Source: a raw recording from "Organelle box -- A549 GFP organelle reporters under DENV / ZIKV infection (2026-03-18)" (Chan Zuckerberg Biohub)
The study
Live A549 human lung adenocarcinoma cells, each well carrying one GFP-tagged organelle marker, are imaged in 3D every 6 h on a spinning-disk confocal, either uninfected (two wells) or infected with Dengue or Zika virus.

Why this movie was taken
It is one of 17 uninfected control fields for the ATG101 marker (wells A4 and B4; this one is A4), for comparison with 9 Dengue and 9 Zika fields. Left panel: GFP-tagged ATG101, a marker for autophagosome formation sites, as a maximum projection that may not span the whole cell depth (gamma 0.7, fixed contrast; the brightest parts can saturate). Right panel: label-free phase of the same field, one plane, reconstructed from brightfield. Scale 0.353 µm per pixel. There are only 4 frames, at 0, 6, 12 and 18 h after the first frame, so cells can move, divide or detach unseen between frames. No virus was added to this well. Bleaching, drift and focus are not corrected. Nobody selected the field for what it shows; it may be uneventful, and fields of one well may overlap.

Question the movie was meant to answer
In uninfected cells, what do the ATG101-GFP signal and the cells' number, shape and arrangement look like over 18 h, and does anything change?

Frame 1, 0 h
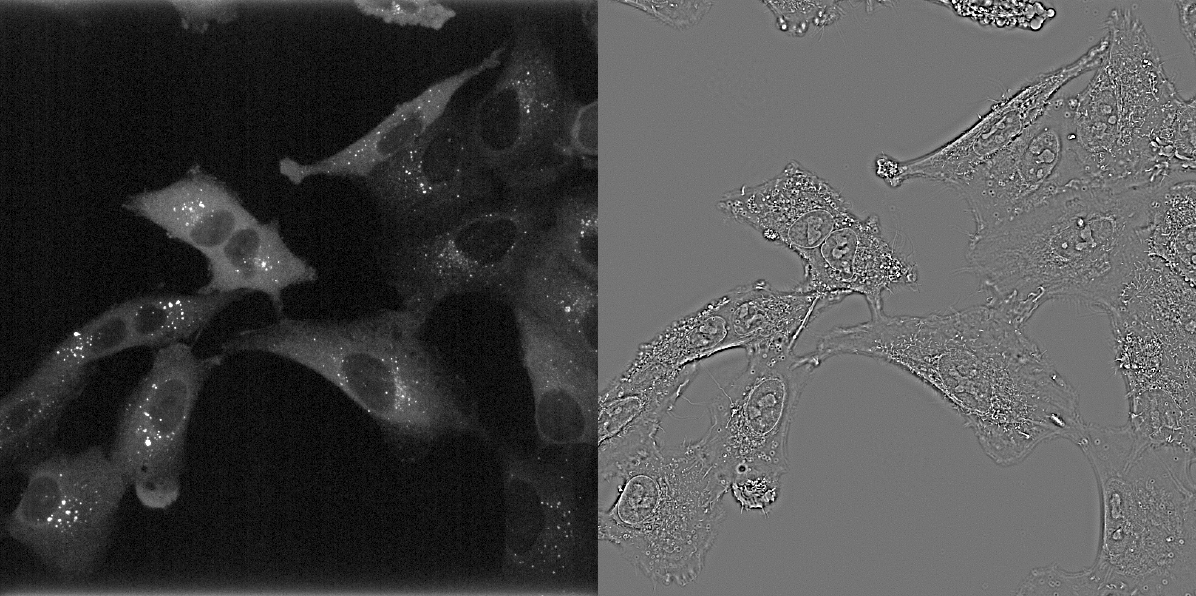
These A549 lung epithelial cells carry GFP-tagged ATG101, a subunit of the ULK1 complex (with ULK1, ATG13 and FIP200) that starts autophagosome formation. From other work, ATG101 binds and stabilises ATG13. In fed cells mTORC1 restrains the complex and most of it stays dispersed in the cytosol; when autophagy is induced, it gathers at sites on the ER where the new membrane grows, each usually lasting only minutes. Frames 6 h apart can therefore sample how many foci cells hold, but cannot follow single foci. This uninfected well provides the baseline for judging whether Dengue or Zika alters that pool.

The cells are now well spread and subconfluent, joined in a loose network with open ground to migrate or divide into. ATG101 fills the cytoplasm and is much weaker in the nuclei; its level varies between cells, probably through unequal expression. Nearly all the cells also hold puncta, mostly clustered beside the nucleus. Small ones fit basal initiation sites; the largest could be tagged-protein aggregates or lysosomal material, which this marker alone cannot separate. In the brightest cell body two nuclei share evenly labelled cytoplasm, with puncta at their outer sides, suggesting recently divided sisters or one binucleate cell.

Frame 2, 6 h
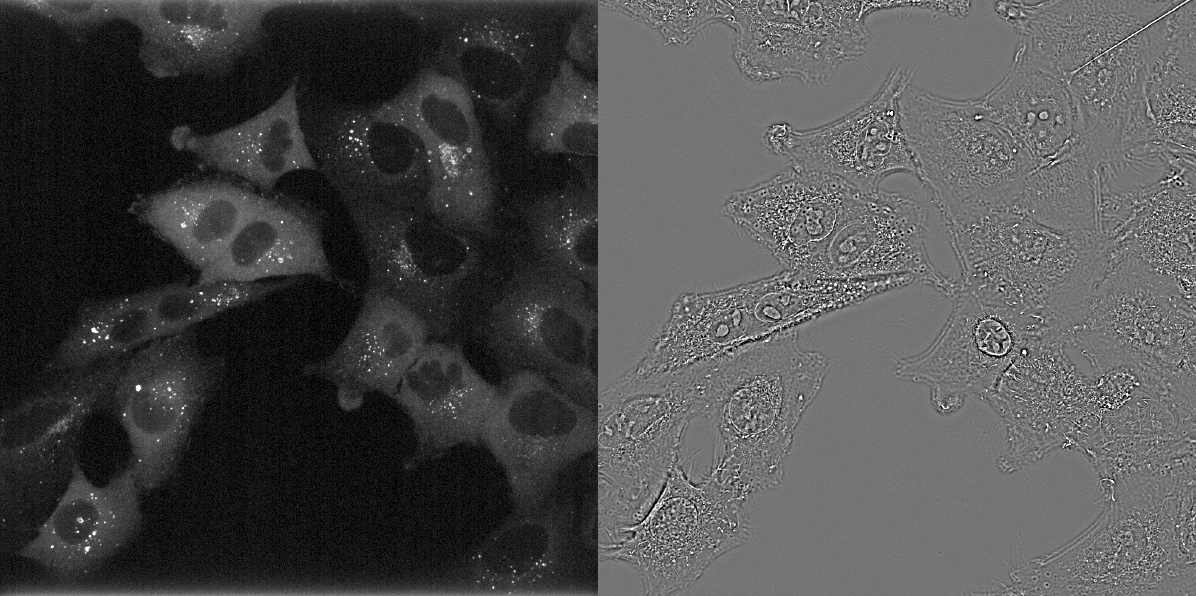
The cells keep cycling and migrating, with no sign of a field-wide autophagy response. Where one large cell spread at the centre, two smaller ones now lie side by side across a narrow cleft, with similar ATG101 levels. They are probably its daughters, though mitosis fell between frames and migration could also explain them. One has a lobed nucleus, perhaps from recent nuclear reassembly or uneven chromosome segregation. The spindle-shaped cell above has apparently shortened and moved away from its neighbours, also with a lobed nucleus; a similarly bright cell has appeared nearby, possibly its sister.

Most cells still hold juxtanuclear puncta over a diffuse cytosolic pool, including the probable daughters, so the clustering persists or re-forms after division. A few larger puncta look hollow, favouring ATG101 around vesicles over solid aggregates; they could be autophagic or endolysosomal. The brightest two nuclei remain paired, leaving their status open.

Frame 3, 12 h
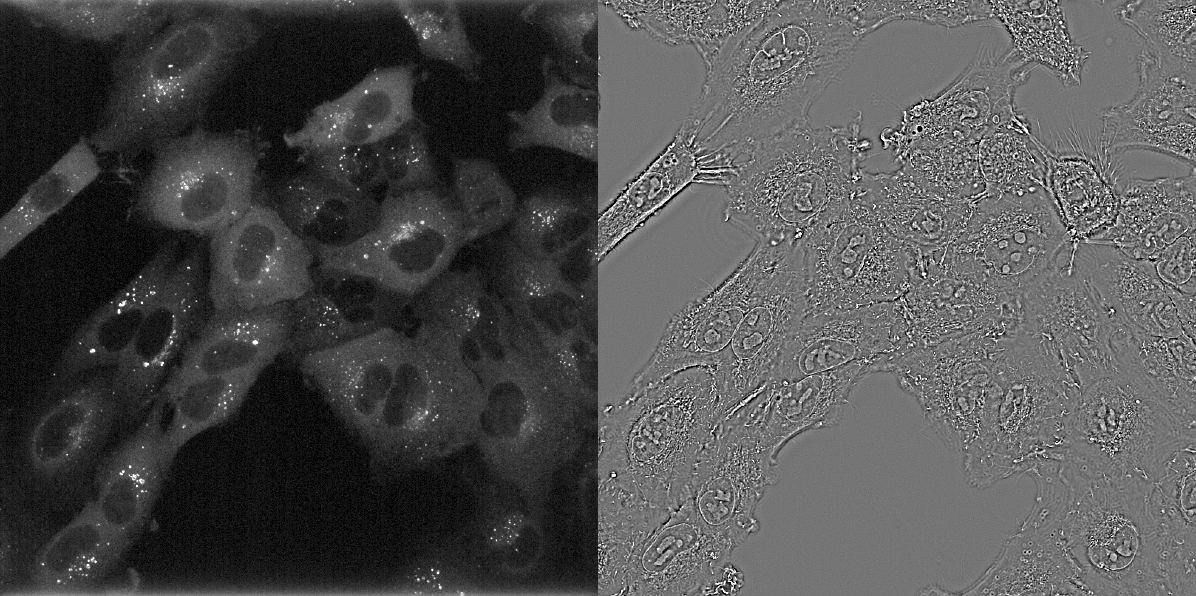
The population keeps growing and closing its gaps, and one cell is dividing. A compact cell near the right, held by retraction fibres, has no interphase nucleus: ATG101 fills it except for two dark bars about 10 µm apart, as expected for chromosome sets separating in anaphase. It holds only about four foci, against 14 and 37 in two neighbours. In other cells ULK1 and ATG13 are diffuse in mitosis (PMC7282624) and ATG13 imaging shows autophagy initiation repressed (PMC7138195), although the first study reports that autophagy stays active. Dispersal of the complex is therefore the likely reading, but flux is not shown.

The brightest paired nuclei now appear to lie in two separately outlined cells, each with its own juxtanuclear puncta; if these are the same cells, they were probably sisters. At the lower left, neighbouring cells matched in ATG101 level are probably new daughters.

The earlier central pair is less clear: at its place two nuclei now touch within apparently shared cytoplasm. Overlapping daughters, failed cytokinesis or replacement by other cells could all explain this. In the elongated body at the left, two nuclei have stayed together since 0 h with puncta at their outer sides, so it may be binucleate. Most cells, including a narrow one newly arrived at the left edge, keep clustered puncta, without a shared autophagy response.

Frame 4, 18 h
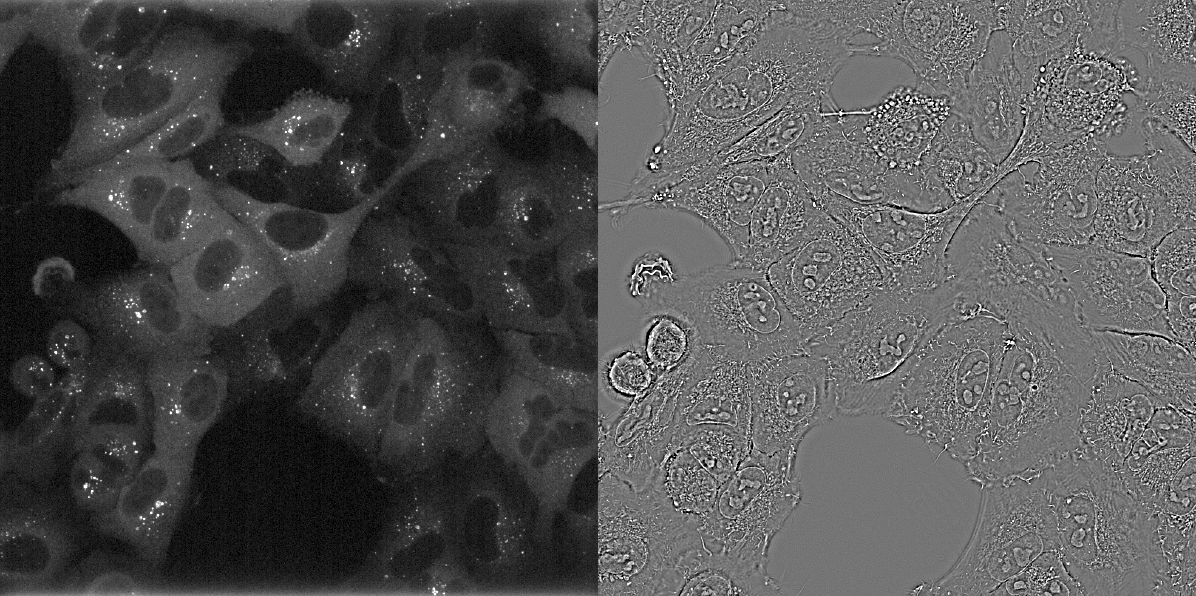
The uninfected cells keep growing and rearranging into a denser layer without a shared change in ATG101: cell-free ground falls from about 23% to 12% of the field, while foci per labelled area stay about the same. The upper gap has largely filled, and the lower one is smaller and ringed by spread cells. A process about 3 µm wide at its narrowest now links a well-labelled cell near the centre to a cell with a knobbly edge toward the upper right. It widens into both, so it could be the trailing tail of either or two overlapping processes. Puncta line one side of the central cell's nucleus.

At the left, two compact round cells lie side by side, both still holding puncta, so they could be daughters before respreading or cells detaching. The crescent-shaped, crumpled body above them is more probably dying or debris. Two cells elsewhere have knobbly edges, perhaps from blebbing or retraction.

Between the central pair of nuclei a boundary is now clear, with ATG101 falling to about half along its lower part, so these are probably two abutting cells. Among the brightest cells, two nuclei lie close together beside a separately outlined third; one of the 12 h cells may have divided, or a similar cell may have joined. At the lower right two strongly lobed nuclei face each other across a boundary with puncta on their outer sides, as in sisters after a faulty mitosis, though overlap or normal variation is possible. Most cells retain juxtanuclear puncta over a diffuse pool, supporting a stable but variable baseline.

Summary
ATG101 belongs to the ULK1 complex, which from other work stays mostly dispersed in the cytosol of fed cells and gathers at ER sites when autophagosomes form. Here, uninfected A549 cells showed a diffuse cytoplasmic pool, weaker in nuclei, plus mostly juxtanuclear puncta. At 0 h they formed a loose, subconfluent network. By 6 h two smaller cells occupied the place of one large central cell, probably its daughters, and neighbours had rearranged. By 12 h the cells had packed more closely across the centre, and one compact cell was dividing, apparently in anaphase, with ATG101 spread through it and few foci. By 18 h the upper gap had largely filled and the lower one had narrowed. A long process linked two cells, two compact cells lay beside a probably dying cell or debris, and two had knobbly edges. Proliferation and migration probably both raised density. ATG101 kept a similar pattern in interphase cells, so basal foci were probably maintained or replaced, although turnover of single foci cannot be seen at 6 h intervals.

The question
The movie answers this partly. All four frames show ATG101-GFP as a diffuse cytoplasmic pool with clustered puncta, differing in level and number between cells. Foci stayed at about 21 to 27 per 1000 µm² of labelled area, and the median labelled-area intensity was nearly constant; two other uninfected fields gave 21 to 25 foci per 1000 µm². Visible nuclei rose from 18 to about 40 by eye from 0 to 18 h, although cells also crossed the field edges, and cell-free ground fell from about 47% to 12%. Spread or spindle-shaped cells in an open network (0 h) became a denser, more polygonal layer (12 and 18 h), with a few compact cells. Small changes in foci per cell, or ones hidden by focus or overlap, cannot be excluded. Puncta alone do not measure autophagic flux, and these few fields cannot define the full control range or show whether either virus changes it.

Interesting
1. The 12 h anaphase-like cell held about four foci, against 14 and 37 in two neighbours. Dispersal of the ULK1 complex in mitosis would fit other work (PMC7282624, PMC7138195), although those studies disagree on whether autophagy stays active. Cells in mitosis in another uninfected field still held a few bright puncta, so some may outlast division. Confidence is high for mitosis and low to moderate for loss of foci; a DNA label and imaging every minute would test it.

2. Two nuclei share one elongated body at the left at 0, 6 and 12 h, with puncta on their outer sides, so it could be binucleate. The central pair looked similar at 12 h but showed a boundary between its nuclei at 18 h, so a boundary can be missed in one frame. Lobed nuclei also recur at 6, 12 and 18 h, two of them facing each other at 18 h. Similar nuclei occur in other uninfected fields, so faulty segregation, failed cytokinesis or normal A549 variation are possible. Confidence is low to moderate; membrane, centrosome and DNA labels with frequent imaging would distinguish them.

3. Large puncta occur in many cells at every time point, and a few look hollow at 6 h. ATG101 may surround autophagic or endolysosomal vesicles, but overexpression aggregates remain possible. Confidence is low; endogenous tagging, co-imaging with FIP200, LC3 and LAMP1, and ULK1 or VPS34 inhibition would separate initiation sites from other structures.

